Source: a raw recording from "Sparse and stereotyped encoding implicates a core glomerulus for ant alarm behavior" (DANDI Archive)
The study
The authors image odour-evoked calcium signals in the antennal lobe, the first smell centre of the brain, in living clonal raider ants (Ooceraea biroi). They ask how alarm pheromones are represented across its glomeruli and how alike this is between individuals. General odorants and a paraffin oil control were also tested.

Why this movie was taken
It is one of many single-odour trials, not chosen for what it shows. A worker (ant1-m4-d21-y2022, 92-99 days into adulthood) received the alarm pheromone 4-methyl-3-heptanone (12%) from 2.3 to 7.3 s. Olfactory sensory neurons express GCaMP6s (ObirOrco-QF2, 15xQUAS-GCaMP6s), brighter when calcium rises. Right antennal lobe, two-photon; up is lateral, right is anterior, though the picture may be rotated or mirrored. Left: fluorescence, dim planes brightened. Right: largest dF/F among the planes against the first two volumes, black 0% or less to white +150%; falls are not shown, and movement or depth drift can cause speckle, patches or bright edges. Maximum projection of 8 planes 15 µm apart (35-140 µm deep), so depth is lost. 40 volumes, about 1.2 s apart, 0-47.18 s; 0.385 µm per pixel. Sideways movement was corrected per plane; bleaching was not.

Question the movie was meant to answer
Does calcium signal change in the antennal lobe around the pheromone pulse, and if so where, when and for how long?

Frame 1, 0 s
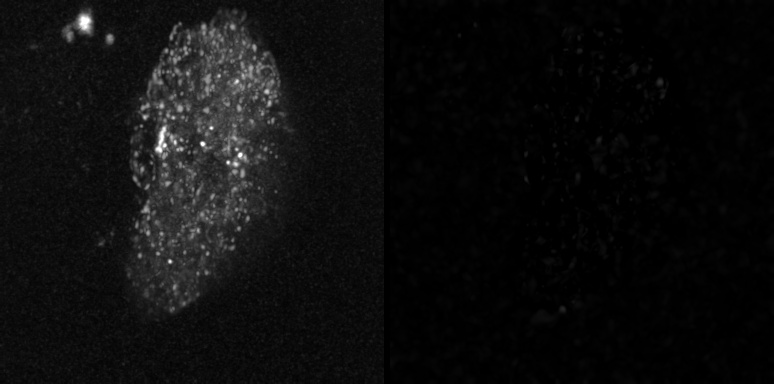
The right antennal lobe of this worker is at rest, before any alarm pheromone has arrived. Olfactory sensory neurons run from the antenna into the lobe and end in glomeruli, about 500 in this species, where they synapse onto projection neurons and local interneurons. As in other insects, neurons sharing a receptor generally converge on the same glomerulus, so an odour's identity becomes a spatial pattern of activity. Odorant binding opens receptor-Orco channels, the neuron depolarizes and fires, and calcium enters its terminals. Because GCaMP6s is driven by Orco, the signal reports this sensory input, not the lobe's output.

Resting GCaMP6s outlines the lobe as an elongated neuropil packed with bright puncta, probably axon varicosities and bundles, some perhaps indicator aggregates or autofluorescent granules. The few bright bodies outside it cannot be identified here. The dF/F map is almost empty, with only faint specks and no glomerulus-sized patch, but this volume is part of its own baseline, so that shows stability over about a second rather than silence; spontaneous firing could persist. From 2.3 s, 4-methyl-3-heptanone will test whether an alarm signal recruits a few glomeruli or many, and for how long.

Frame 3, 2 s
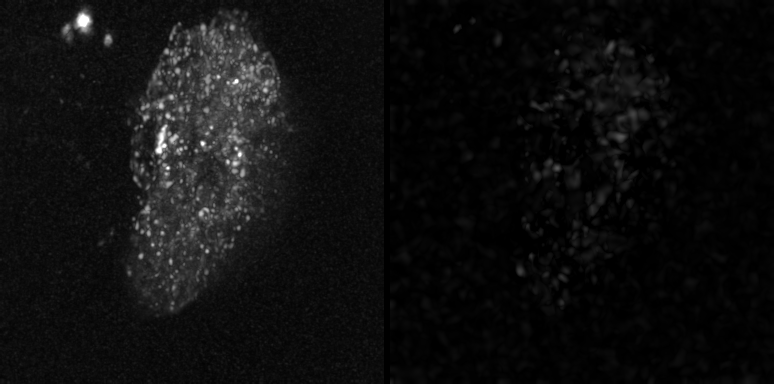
The sensory neurons show no clear odour response yet. This third volume, about 2.4 s by the volume spacing, starts just as the pheromone pulse opens, so vapour may barely have reached the antenna, and GCaMP6s still needs some hundreds of milliseconds to brighten once receptor neurons fire.

Faint dF/F patches now dot much of the lobe, somewhat more on its upper, anterior side, but all are weak and none stands out as one filled glomerulus. They could be the first calcium entering terminals. More probably they reflect slight tissue movement: several resting puncta have dimmed, brightened or appeared, as if the planes now cut slightly different depths, and specks also appear beside the bright bodies outside the lobe. A muscle twitch or haemolymph pulsation could do this. Some rise is expected anyway, since the two earlier volumes defined the baseline and this one did not. A true response should strengthen in fixed, glomerulus-sized spots over the next volumes.

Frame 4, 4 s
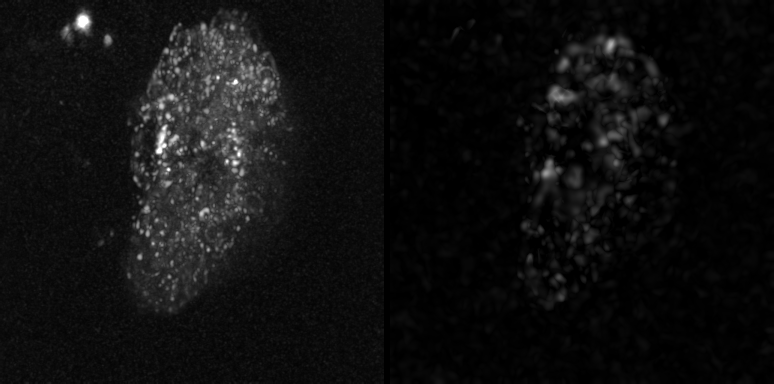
Some sensory neurons may now be responding to 4-methyl-3-heptanone, about 1.3 s after the pulse opened, but tissue movement is mixed into the picture. GCaMP6s dF/F has risen in several smooth, compact patches of plausible glomerular size. The clearest are one near the posterior edge in the lateral part of the lobe, about 7 µm across, a forked one farther medially along that edge, and one at the lateral tip, with weaker patches toward the anterior side. Each reaches roughly 50-60%. The forked patch and its dimmer neighbour grew from faint spots in the previous volume, as calcium accumulating in fixed terminals would, but a structure sliding into a plane can do the same. The fork's limbs could be adjoining glomeruli or incoming axons; the projection cannot separate these.

The resting puncta match their baseline arrangement less well than a volume ago, so the lobe has probably shifted in depth, and several sites brightening together is what such a shift also produces. Signal outside the lobe stays faint, which favours a neural origin for at least some patches. Those that persist through the next volumes, whatever the others do, will be the likelier responses. A patchy pattern would mean that only some receptor types are driven, though weak lobe-wide recruitment is not excluded.

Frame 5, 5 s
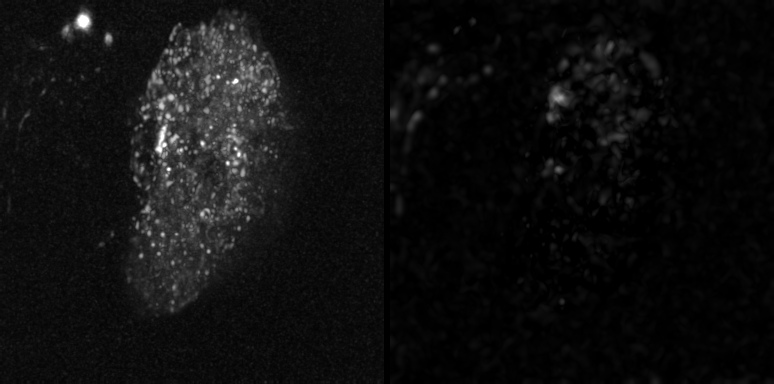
The response to 4-methyl-3-heptanone is now convincing at one site, with the odour still on. The compact patch near the posterior edge, in the lateral part of the lobe, stays almost as bright in the same place, and a small neighbour just medial to it strengthens. This is what sustained calcium in the sensory terminals of one glomerulus, or a tight cluster, would look like.

The forked patch has lost its limbs and shrunk to small spots, while the lateral tip and medial speckle have faded. Receptor adaptation or presynaptic inhibition could cut input this early, but GCaMP6s decays slowly, so a loss of about two thirds or more within one volume more probably reflects movement. The patch that survives it is therefore the better candidate for odour-driven calcium.

Beads and a curved strand, unidentified, have also appeared well posterior to the lobe in both fluorescence and dF/F. They suggest that tissue shifted into the imaged planes, although calcium in fine labelled processes would look similar.

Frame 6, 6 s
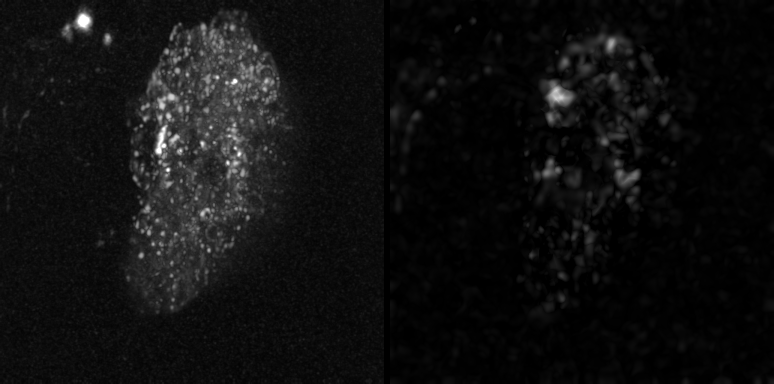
The sensory terminals at a second site, on the anterior side of the lobe, now join the response almost 4 s into the pulse. A V-shaped patch, absent or very faint until now, rises within one volume from near background to about 40% GCaMP6s dF/F, with its fluorescence rising too. An onset more than two seconds after the posterior-lateral site could mean less sensitive or more slowly activated receptors, but a single volume cannot yet exclude a shift in depth.

At the posterior-lateral site, dF/F held steady between 4 and 5 s and now rises to about 80%, filling a broader patch roughly 7 µm across, and its medial neighbour grows with it. This fits continued receptor drive by 4-methyl-3-heptanone, with spikes arriving faster than calcium is cleared and the slow indicator summing them. The two patches could be adjoining glomeruli or lobes of one.

Movement probably adds to this. The forked site and the lateral-tip spot, both of which faded at 5 s, return together, the rounded central patch reappears, and medial speckle increases. The strands posterior to the lobe have partly faded, so the tissue has probably shifted partway back. Those recurring sites need steadier behaviour before they count as responses.

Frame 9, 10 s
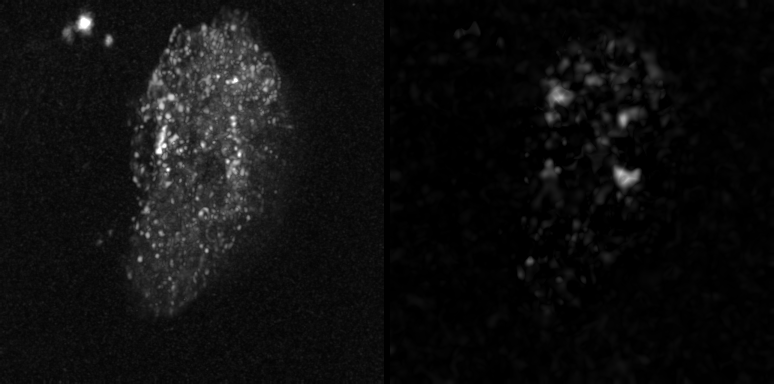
The sensory terminals at the anterior V-shaped site keep accumulating calcium, even though the pheromone pulse closed about 2.4 s ago. GCaMP6s dF/F there climbs at every volume, from about 40% at 6 s to 70% at 10 s, making it the brightest site, and it keeps its place and shape throughout. Another anterior patch, more lateral, emerges at 8 s and has since sharpened, rising to about 40%. In projection neurons of another ant, some glomeruli likewise peak only after the odour ends (PMC2841603). Lingering vapour, slow odorant unbinding or weaker presynaptic inhibition could prolong input here.

The posterior-lateral site is bright overall but alternates: it dips at 7 s, peaks at 8 s and dims again by 10 s. The lateral-tip spot and the forked site dip and return in the same volumes, and the rounded central patch is likewise present at 6 and 8 s but faint at 7 and 10 s. The tissue is probably moving between two positions, so the dimming at 10 s is weak evidence for calcium clearance.

The V rises steadily through these same shifts, which makes depth change an unlikely explanation for it. It is now the best-supported response in the lobe, with its lateral neighbour behind it.

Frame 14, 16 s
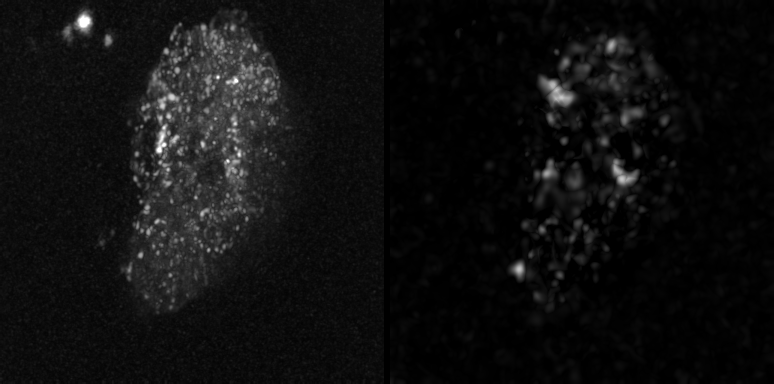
The sensory terminals at the anterior V-shaped site hold their calcium and then begin to decline, while tissue movement dominates the posterior side, more than 8 s after the pulse closed. GCaMP6s dF/F at the V stays near its peak at 11 s and is only slightly lower at 12 s, then weakens and turns into a crescent by 16 s, still near 60%. Its lateral neighbour peaks at 11 s and softens afterwards. Decline over many seconds is slower than GCaMP6s alone should take, so receptor drive probably outlasts the pulse; lingering vapour or slow unbinding could sustain it, but neither is shown.

The posterior-lateral and forked sites and the lateral tip nearly vanish together at 12 s, then return at 13 s, the posterior-lateral one bright again at 16 s. Unstimulated terminals are unlikely to drop and recover together so fast, so the posterior tissue probably slipped out of its planes. The V staying bright through that volume separates it from these sites.

A compact spot on the posterior-medial edge, about 4 µm across, rises from 10 to 12 s and persists. So late an onset argues against direct recruitment by the odour; a bright bead displaced into view or spontaneous firing could explain it. Medial speckle and the central rounded patch have also returned, consistent with growing drift.

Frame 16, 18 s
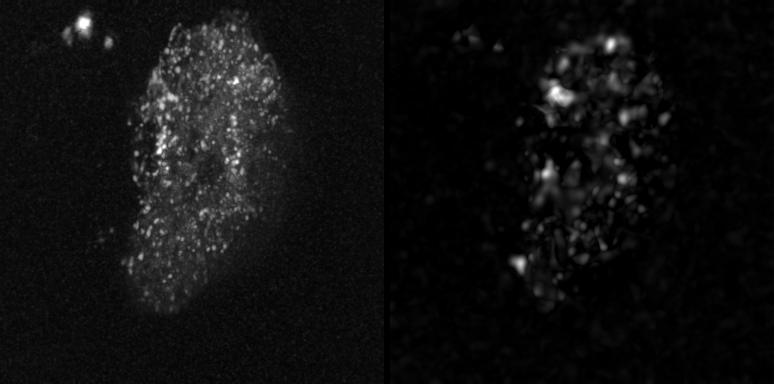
The sensory terminals at the anterior V-shaped site are probably losing calcium, about 11 s after the pulse closed. GCaMP6s dF/F there shrinks stepwise from a crescent at 16 s to a small spot at 18 s, falling to about half its peak. It falls in the very volume in which the sites that follow tissue movement all brighten, so a shared depth shift does not easily account for it. Waning receptor drive and calcium clearance fit better, although the change of shape suggests that some local movement contributes. Its lateral neighbour does not fall with it.

The posterior-lateral site does the opposite, staying compact and becoming brighter than during the odour. GCaMP6s alone usually decays within a few seconds, so this needs either continued firing, perhaps from lingering 4-methyl-3-heptanone, or a lasting depth offset. The lateral-tip spot brightens again, and specks return beside the bodies outside the lobe, so displacement is clearly contributing.

The forked site has regained limbs much like those at 4 s, long after the odour. This makes it a poor candidate for odour-driven calcium.

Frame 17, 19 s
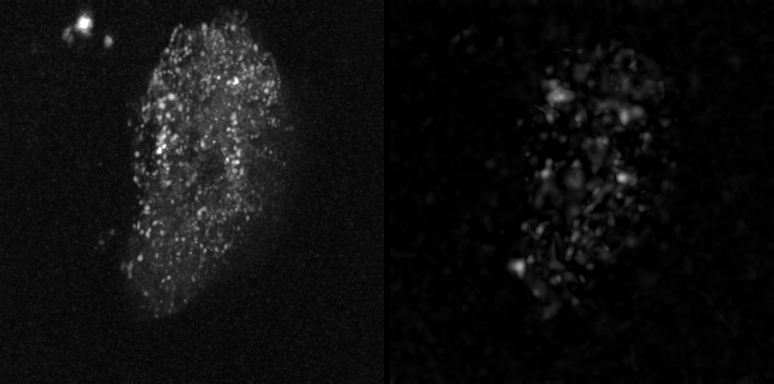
The sensory terminals at the posterior-lateral site now give a weaker GCaMP6s signal, about 12 s after the pulse closed, but calcium clearance is probably not the main cause. Its dF/F drops within one volume while the lateral-tip spot collapses to a faint ring, the forked site dims and the specks beside the bodies outside the lobe nearly vanish. Loss shared by neural and non-neural structures points to tissue slipping back toward its baseline depth, so part of the brightness at 18 s was probably displacement.

The posterior-lateral patch nevertheless keeps its place and glomerulus-like size, so some lingering calcium remains possible. The two anterior sites barely change: the lateral one holds, and the remnant of the V stays a small spot, pausing the decline I described at 18 s. That remnant is now bead-sized and may be a shifted punctum rather than active terminals. Fresh oblique streaks in the medial lobe also fit continuing drift.

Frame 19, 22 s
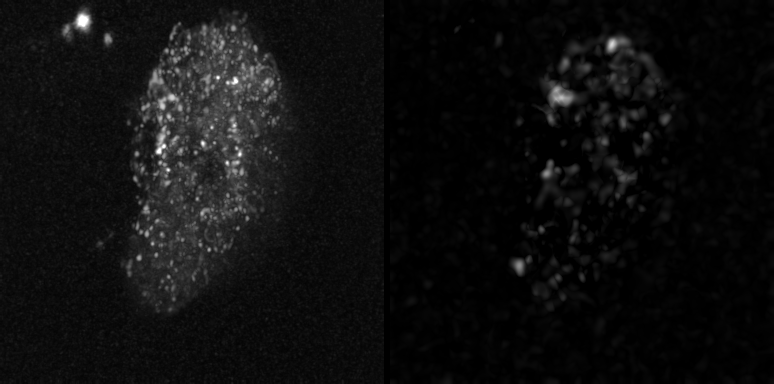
The sensory terminals at both anterior sites are losing GCaMP6s signal about 14 s after the pulse closed. The lateral one, which had peaked near 11 s and fluctuated since, breaks into dim fragments by 21 s and stays that way. The V site's bright spot dims more gradually, to about a third of its peak. Both fall while the posterior-lateral site and lateral tip rise, so this direction fits calcium finally clearing as receptor drive ends. The rounded central patch fades too and medial speckle thins, so a depth shift may still contribute.

The lobe's lateral tip brightens over the same two volumes, with a faint arc along its anterior margin. A rim-hugging rise this late, at a spot that has repeatedly come and gone, is more likely displaced tissue than new odour input. The V's limbs faintly reappear, so the change of shape I described at 18 s was at least partly movement, even though the site as a whole keeps dimming.

The posterior-lateral site stays compact and bright, and the forked and posterior-medial spots persist. Such long persistence could be lingering receptor drive, but a lasting depth offset is at least as likely.

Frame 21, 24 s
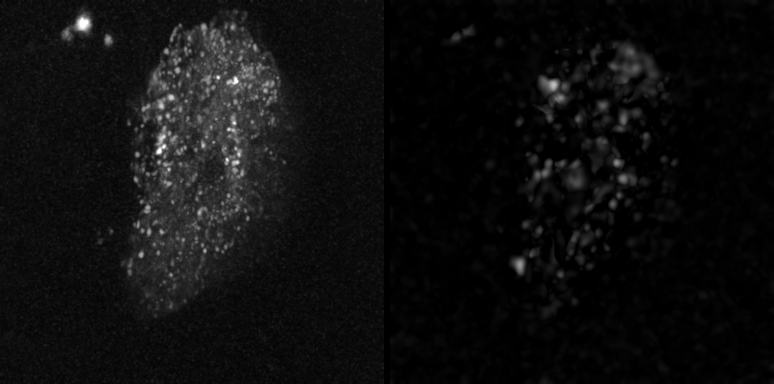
The sensory terminals show no convincing new odour input about 17 s after the pulse closed; the lobe has probably shifted in depth again. At the posterior-lateral site, GCaMP6s dF/F dims slightly at 23 s, then its peak jumps toward the lobe's posterior-lateral edge by 24 s, leaving a smaller spot near the old position. Calcium can fade in a terminal, but a glomerulus does not relocate, so a different piece of tissue now probably dominates the projection. This weakens lingering receptor drive as the explanation for the site's long persistence, though not for its rise during the odour.

The lateral-tip spot fades while a dim, glomerulus-sized patch fills in just anterior to it, and the central rounded patch returns. Specks beside the bodies outside the lobe return too, favouring displacement over delayed recruitment. The V is now only separate small spots, consistent with calcium clearance but not proof of it. The posterior-medial spot is unchanged.

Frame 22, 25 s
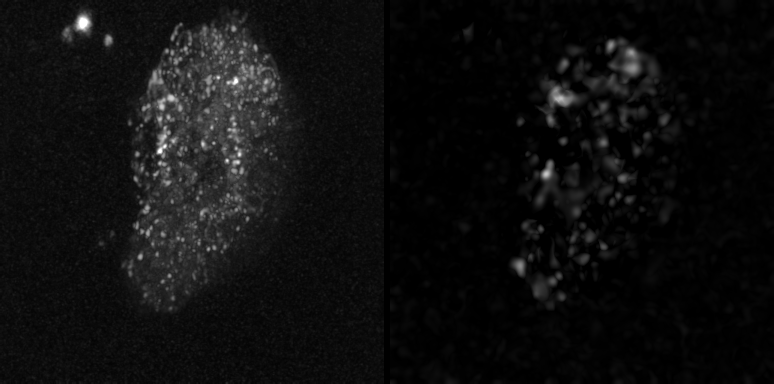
The sensory terminals again show no clear new odour input, about 18 s after the pulse closed, and most of the change looks like the lobe shifting between depths. At the posterior-lateral site, the GCaMP6s dF/F peak moves back from the lobe's edge toward its earlier position and spreads into a crescent. This quick reversal supports displacement as the cause of the 24 s jump, while some lingering calcium in the original glomerulus remains possible.

The forked site brightens and regains its limbs, as at 4 and 18 s. A shape that recurs without a known stimulus is more likely a structure moving through the planes than a repeated response. The central rounded patch fades, and a dim patch appears at the lobe's medial end.

The patch anterior to the lateral tip strengthens into two lobes. Spontaneous firing could do this, but so could drift. Specks beside the bodies outside the lobe nearly vanish even as these sites brighten, so the lobe may move partly independently of them, making those specks an imperfect motion check.

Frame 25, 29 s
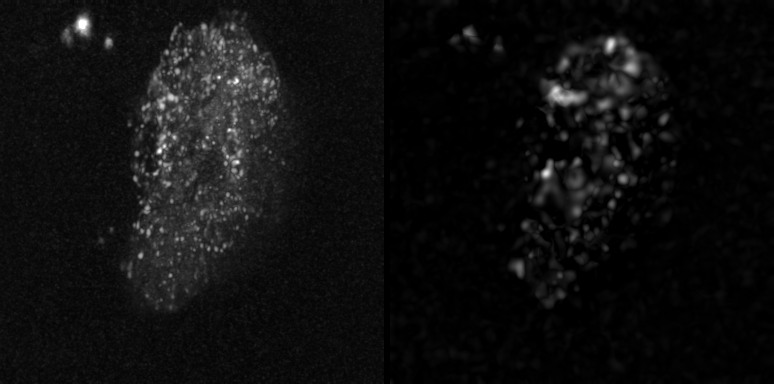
The sensory terminals show no clear new odour input about 22 s after the pulse closed, and lobe movement probably still drives most of the change. At the posterior-lateral site, GCaMP6s dF/F spreads anteriorly into a band by 27 s, dims at 28 s and recovers at 29 s. The lateral-tip spot and forked site dip and return with it, and specks beside the bodies outside the lobe fluctuate similarly, so those specks track movement better here than I allowed at 25 s. Terminals driven by lingering pheromone should not fall and recover together with non-lobe structures.

The central rounded patch strengthens instead during that dip and becomes a ring of glomerular size. Ant sensory axons may end mainly in a glomerulus's outer layer, as in honeybees, so this could be a glomerulus cut in cross-section as it shifts into view. The patch anterior to the lateral tip condenses and peaks around 27–28 s, then softens; spontaneous firing remains possible there. The medial-end patch breaks up, giving no sign of sustained activity.

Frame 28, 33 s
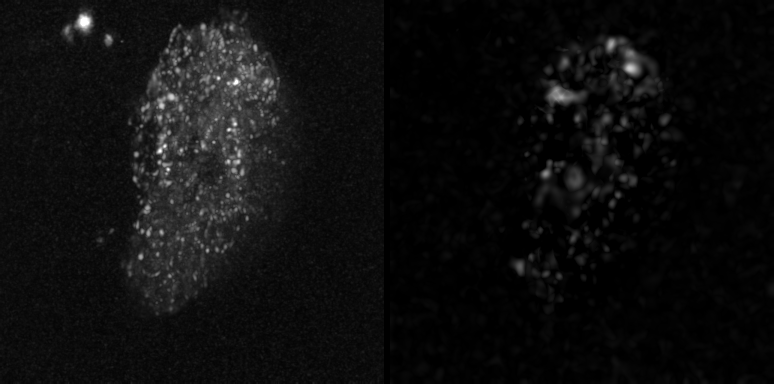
The sensory terminals show no clear new odour input about 25 s after the pulse closed; GCaMP6s dF/F falls across most of the lobe instead, probably as the tissue settles closer to its baseline depth. The posterior-lateral band dims over several volumes but keeps its outline, while by 33 s the forked site's limbs fade and medial speckle thins. Calcium clearance might contribute, but such a shared decline across sites with different histories favours movement.

Specks beside the bodies outside the lobe nearly vanish by 30 s, while the lobe stays bright through 31 s. They therefore track its movement less reliably than I concluded at 29 s.

The central ring holds its shape and dims only slightly, consistent with a glomerulus in cross-section at a steady depth offset. Just anterior to the lateral tip, one compact spot brightens against the general decline as its fainter surroundings fade. Spontaneous firing could do this, but a structure moving into a plane is equally plausible.

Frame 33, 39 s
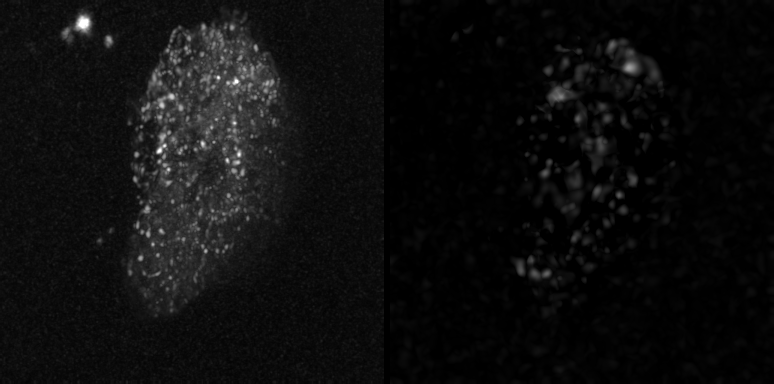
The sensory terminals show no convincing new odour input about 31 s after the pulse closed. The posterior-lateral band, lateral-tip spot and a strip along the lateral rim brighten together in GCaMP6s dF/F at 35-36 s, and the forked site regains its limbs. By 38 s they collapse within one volume, and by 39 s the posterior-lateral patch partly recovers and the lateral-tip spot does so faintly. That drop is too abrupt and too widely shared for calcium clearance, so the lobe has probably shifted in depth and back. The settling I inferred at 33 s was therefore only temporary.

Specks beside the bodies outside the lobe strengthen as these sites collapse, which fits a different displacement there.

The compact spot anterior to the lateral tip stays bright through the collapse, dimming only modestly. Ongoing spontaneous firing could sustain it, but so could a lasting offset in a plane less affected by this shift. Its late onset argues against a direct response to 4-methyl-3-heptanone.

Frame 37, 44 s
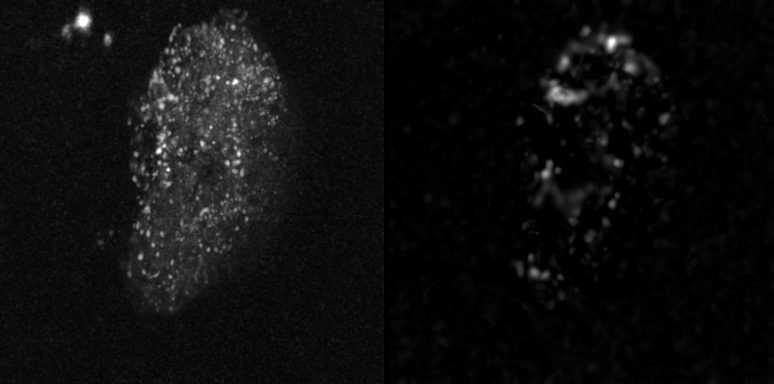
The sensory terminals show no convincing new odour input about 36 s after the pulse closed; the lobe has probably returned to the depth it occupied at 35-36 s. GCaMP6s dF/F changes little laterally until 41 s. By 42 s the lateral-tip spot flares within one volume, an arc appears along the lateral rim, and the posterior-lateral patch brightens, lengthening anteriorly into a band by 44 s. The forked site regains its limbs over the same volumes. The same set of structures returning together, without a known stimulus, points to tissue moving between two positions. Synchronous spontaneous firing could also do this, but would not readily explain the limbs' repeated return.

The central patch fades, and the specks beside the bodies outside the lobe disappear as the lateral sites brighten, again the opposite of the lobe. The compact spot anterior to the lateral tip barely changes, dimming slightly by 44 s, so it remains compatible with either steady spontaneous firing or a lasting depth offset.

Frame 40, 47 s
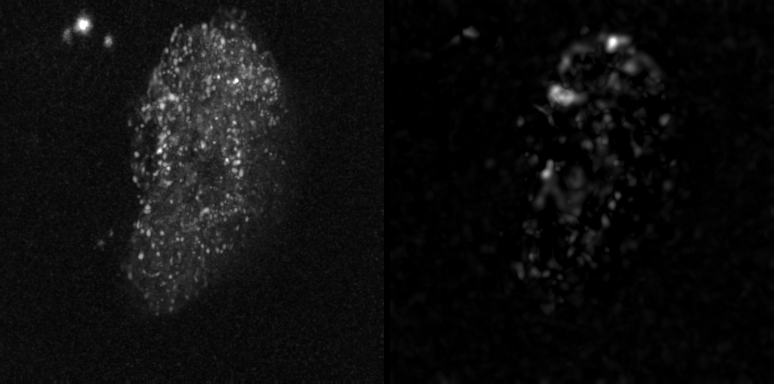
The sensory terminals show no convincing new odour input as the recording ends, almost 40 s after the pulse closed; the lobe probably keeps moving between the same depths. By 45 s the lateral-tip spot and rim arc collapse, and the posterior-lateral GCaMP6s dF/F peak jumps to the lobe's edge, as at 24 s. By 47 s all return nearly as they were at 44 s. Calcium clearance would not reverse this way, and a glomerulus cannot relocate.

The central ring reappears at 45 s and stays when the lateral sites recover, so different depths probably shift partly independently. Specks beside the bodies outside the lobe now return with the lateral sites, so the opposition I noted at 44 s is not a rule.

The compact spot anterior to the lateral tip persists but keeps dimming, cause unresolved. Nothing remains at the anterior V. That site rose once, smoothly, during and just after the pulse and then declined without following the lobe's shifts, so it is the best-supported response to 4-methyl-3-heptanone. The early posterior-lateral rise probably contains a response too, but movement prevents any estimate of its duration.

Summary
Olfactory sensory neurons carry odour signals from the antenna into the antennal lobe. As in other insects, neurons sharing a receptor probably converge on one glomerulus, and GCaMP6s reports calcium in these inputs. At 0 s the map was nearly empty, which is expected because that volume helped define the baseline. Compact patches appeared by 4 s, during the 4-methyl-3-heptanone pulse, partly with tissue movement. The posterior-lateral patch held from 4 to 5 s, rose to about 80% by 6 s and then alternated. The anterior V emerged at 6 s, climbed smoothly to about 70% at 10-11 s, fell to half by 19-21 s and was only small spots by 24 s. A more lateral anterior patch appeared at 8 s, peaked near 11 s and fragmented by 21 s.

Movement ran through the whole recording. The posterior-lateral, forked and lateral-tip structures repeatedly faded and returned together without a known stimulus, and by 47 s the posterior-lateral and lateral-tip patches were as conspicuous as at 6 s. The V did not follow these shifts, and it was gone by the end.

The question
Yes, at least at one site. Calcium rose at the anterior V from 6 s, peaked 2-4 s after the pulse closed and took about another 10 s to fall to half. In another trial of the same pheromone in this ant, a site at the same place rose and fell with almost the same course, and in a trial of 6-methyl-5-hepten-2-one it barely changed. The posterior-lateral site rose in all three trials, so it is probably a response too, shared by both odorants or partly caused by movement at pulse onset. Here it has no reliable end, since displacement can explain its late brightness. The V's lateral neighbour is a weaker candidate, from 8 s. Most medial speckle is probably movement. Widespread strong recruitment is not seen, but weak responses, and decreases, could be missed. Without the paraffin oil control, odour specificity remains provisional.

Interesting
The anterior V strengthened after the pulse closed. In projection neurons of another ant, some glomeruli also peak after the odour and return slowly (PMC2841603), and intense pulses leave fly sensory neurons firing, normally curtailed at their terminals by presynaptic GABA receptors (PMC4994068). Lingering vapour, slow unbinding or weak inhibition could therefore delay its peak here. Confidence is moderate to high in the response and low in the mechanism. Measured odour delivery, a calcium-independent red reference and GABA receptor blockers would separate these.

Strands posterior to the lobe appeared at 5 s, while the odour was on, and faded over about 4 s. Fainter signals in the same region peaked at 5-6 s in this ant's other two trials, so the event seems locked to the pulse rather than to one odorant. A movement triggered by odour or airflow is most likely; calcium in fine labelled processes is possible. Confidence in pulse-locking is moderate, in the cause low. Filming the body during pheromone, oil and air trials would test it.

The central patch sometimes formed a glomerulus-sized ring, clear at 29 and 47 s. Sensory axons may terminate mainly in a glomerulus's outer layer, as in honeybees (PMC4148592). Confidence is low, because projection can create rings. High-resolution single planes with synaptic and projection-neuron labels would show it.

